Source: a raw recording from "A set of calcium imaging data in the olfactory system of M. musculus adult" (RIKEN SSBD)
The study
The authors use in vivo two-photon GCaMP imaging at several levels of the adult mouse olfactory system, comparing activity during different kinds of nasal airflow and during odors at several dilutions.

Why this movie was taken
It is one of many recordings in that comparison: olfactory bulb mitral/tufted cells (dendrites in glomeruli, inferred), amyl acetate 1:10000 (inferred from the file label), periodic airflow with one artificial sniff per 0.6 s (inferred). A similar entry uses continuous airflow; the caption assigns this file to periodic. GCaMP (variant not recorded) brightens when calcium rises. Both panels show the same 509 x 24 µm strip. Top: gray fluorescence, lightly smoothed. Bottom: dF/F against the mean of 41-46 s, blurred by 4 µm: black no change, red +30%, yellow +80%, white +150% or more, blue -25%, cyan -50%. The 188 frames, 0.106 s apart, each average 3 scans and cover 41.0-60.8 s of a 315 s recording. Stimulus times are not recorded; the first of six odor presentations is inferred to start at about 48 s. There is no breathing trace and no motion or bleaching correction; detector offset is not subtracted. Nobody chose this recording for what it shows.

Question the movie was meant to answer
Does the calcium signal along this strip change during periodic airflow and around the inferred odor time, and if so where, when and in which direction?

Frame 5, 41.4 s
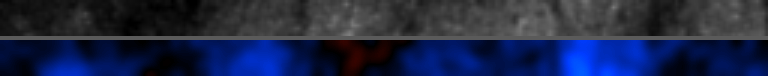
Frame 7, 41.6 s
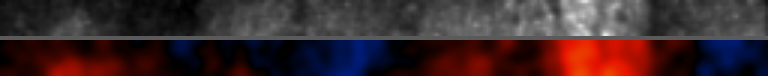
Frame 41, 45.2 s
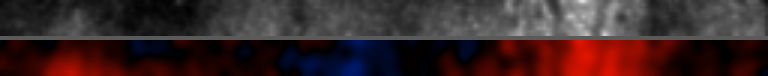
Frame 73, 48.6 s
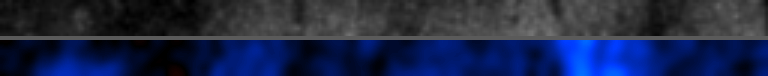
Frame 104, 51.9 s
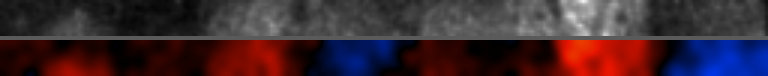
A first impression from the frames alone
A domain's place in the sniff cycle predicts the sign of its odor response. Seen: near 45.4 and 56.2 s the tissue between the late and brightest domains is raised while the brightest is already below its mean, so this tissue is also late-phase. The farthest domain joins it at 45.4 s. At 48.7-49.5 s every late-phase domain is excited: the late and farthest domains reach 150% or more, and the tissue between reaches roughly 40-100%. The early or middle-phase domains (brightest, outer dimmer, beside the late one) all lose height in their rises. Inference: sniff phase may mark two groups of glomeruli, one driven early by airflow and weakened during odor, the other late and odor-driven. The earlier notes did not include the intervening tissue's late phase. With only about six domains and one presentation, the match could be chance or reflect which receptors bind amyl acetate.

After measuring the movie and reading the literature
Sniff timing only loosely matches odor response sign
In one strip of mouse olfactory bulb given one odor once, the patches that light up latest in each odor-free sniff were among those the odor excited, but two patches with nearly the same timing responded in opposite directions, and the two latest patches became early during the odor, so sniff timing did not sort six patches into two clean groups.

First, what could not be tested. The proposal that sniff phase predicts odor response needs many glomeruli, several odors and repeated presentations. Only one odor presentation, in six domains of one strip, was available, and the one other movie has no usable sniff rhythm.

Mitral and tufted cell dendrites follow the pulsing airflow even without odor. The rhythm is steady at 0.598 s and keeps step before and after odor. At 45.4 s the intervening tissue and farthest domain are raised while the brightest is already down. During odor three domains rise strongly; the other three fall below every odor-free window of equal length. The intervening tissue is a domain of its own, not blurred light: under continuous airflow its parts fluctuate together and independently of both sides.

The grouping is weaker. Lags behind the brightest domain are graded: about 0 for the outer domain, 55 ms beside the late one, 70 for the intervening tissue, 105 for the farthest, 135 for the late one, whichever part of each domain is measured. The order agrees with response sign in 6 of 6 domains, but the intervening tissue sits only 13-16 ms (intervals exclude zero) from a domain of opposite sign, and over 30 ms from its supposed groupmates. Lag against signed response gives rho 0.83, p 0.058, ranging from 0.103 with an assumed detector offset to 0.017 in the top half. Relative oscillation size does as well; raw size does not.

Two results go against 'late and odor-driven'. In 2 of 3 excited domains, the late and farthest, the odor moves the cycle about 60-150 ms earlier. Trough times, immune to display clipping, agree, and adding an odor step to an unchanged rhythm does not reproduce it. The third, the intervening tissue, does not advance. Under continuous airflow 3 of 3 excited domains are excited again, but at most 1 of 3 weakened domains is lowered; two are slightly raised.

Seen, then, is a graded order that agrees with sign, and an odor-time advance in two domains. Causes are untested. By inference, receptor identity decides what amyl acetate excites, while other domains lose part of their airflow rhythm through lateral inhibition, reduced sensory input or changed airflow. No stimulus or flow trace separates these.

The nearest paper opened, PMC6030445, links sniff phase to response sign across cell types; PMC6597857 finds no unambiguous mapping of M/T subtype to polarity. A version for glomeruli was not seen in the passages read, and the likely source paper could not be opened. This movie cannot establish it. The decisive test is lag, oscillation size and signed response across many glomeruli and several odors.

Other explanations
R1. Airflow phase truly marks odor-response groups (about 12%). For: order agrees in 6 of 6, stable to ROI choice. Against: B versus D, no gap, p 0.058, one odor. Needs many glomeruli and odors; cannot be run here.
R2. Trace amyl acetate in the airflow makes small late peaks in sensitive domains (about 10%). For: C and F are weak and late. Against: precedes the first inferred presentation; after odor C and F fall below baseline (C -0.13 to -0.18, F -0.21 to -0.30). Needs a clean-air recording; not available.
R3. Nasal airflow changes during odor and lowers every airflow drive (about 12%). For: A, B, E all fall, E rebounds (+0.66 against an odor-free maximum of +0.58), and A and E do not fall in continuous flow. Against: unequal losses (A about 20%, E half, B two thirds or more). Needs a flow trace; not available.
R4. Lateral inhibition against odor suppression of sensory input as the cause in A, B, E: not separable. PMC8059884 reports suppressive M/T signals nearly always with reduced glutamate.
R5. D is blurred light from C and E (about 3%). Against: in continuous flow D1-D3 correlate 0.70-0.88 with each other and -0.01 to -0.17 with C or E; sharp lag step at the E border; inner ROI gives the same lag.

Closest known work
Nearest opened: PMC6030445 (passages read; Jordan 2018). Sniff-phase preference predicts the sign of voltage change on fast sniffing without odor, and phase-defined putative tufted cells tend to stronger odor excitation than putative mitral cells. Same: odor-free phase related to response sign. Differs: cells and cell types, not glomerular domains; voltage and spikes. What is left as new is only the glomerular, airflow-driven version, with n = 6 here.
PMC6597857 (passages read): artificial inhalation, M/T calcium; tufted and mitral responses do not map unambiguously to latency, duration or polarity. No glomerular airflow-phase test seen.
PMC8059884 (passages read): suppressive M/T calcium nearly always with reduced glutamate; no airflow-phase-to-sign test seen.
PMC7378796 (passages read): sniff locking and phase of sensory and M/T signals; no phase-to-sign rule for glomeruli seen.
PMC12236928 (passages read): early odor-activated glomeruli suppress later ones; odor latency, not odor-free phase.
PMC3610170 (passages read): clean-air sniffing modulates M/T fluorescence; no phase-to-sign relation seen.
Iwata 2017: not opened, not available.

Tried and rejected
Against my own earlier reading: relative sniff amplitude tracks sign as well as lag does, but raw amplitude does not (p 0.175) and the relative form depends on the unsubtracted offset, so I no longer treat amplitude as the better predictor. B's weakening may persist in continuous flow. D's failure to advance limits the phase advance to 2 of 3.
Artefacts. Averaging: each frame is the mean of 3 scans (0.106 s), coarser than the 13-16 ms B-D gap; that gap rests on fits over about 27 cycles. Scan order across the strip: A and E, far apart, differ by only 1 ms, so no gradient. Clipping: real, but troughs do not clip. Odor step or decay mimicking an advance: not reproduced in 18 of 18 simulations. The excerpt holds one of six inferred presentations, so trial variability is unknown; display scaling limits amplitudes. Light scatter: a check and inner ROIs, a check. Clock drift: within 1 ms. Not run: dark-area bleed in detail; other odors, dilutions, fields. Two last searches for Iwata 2017 failed on quota.

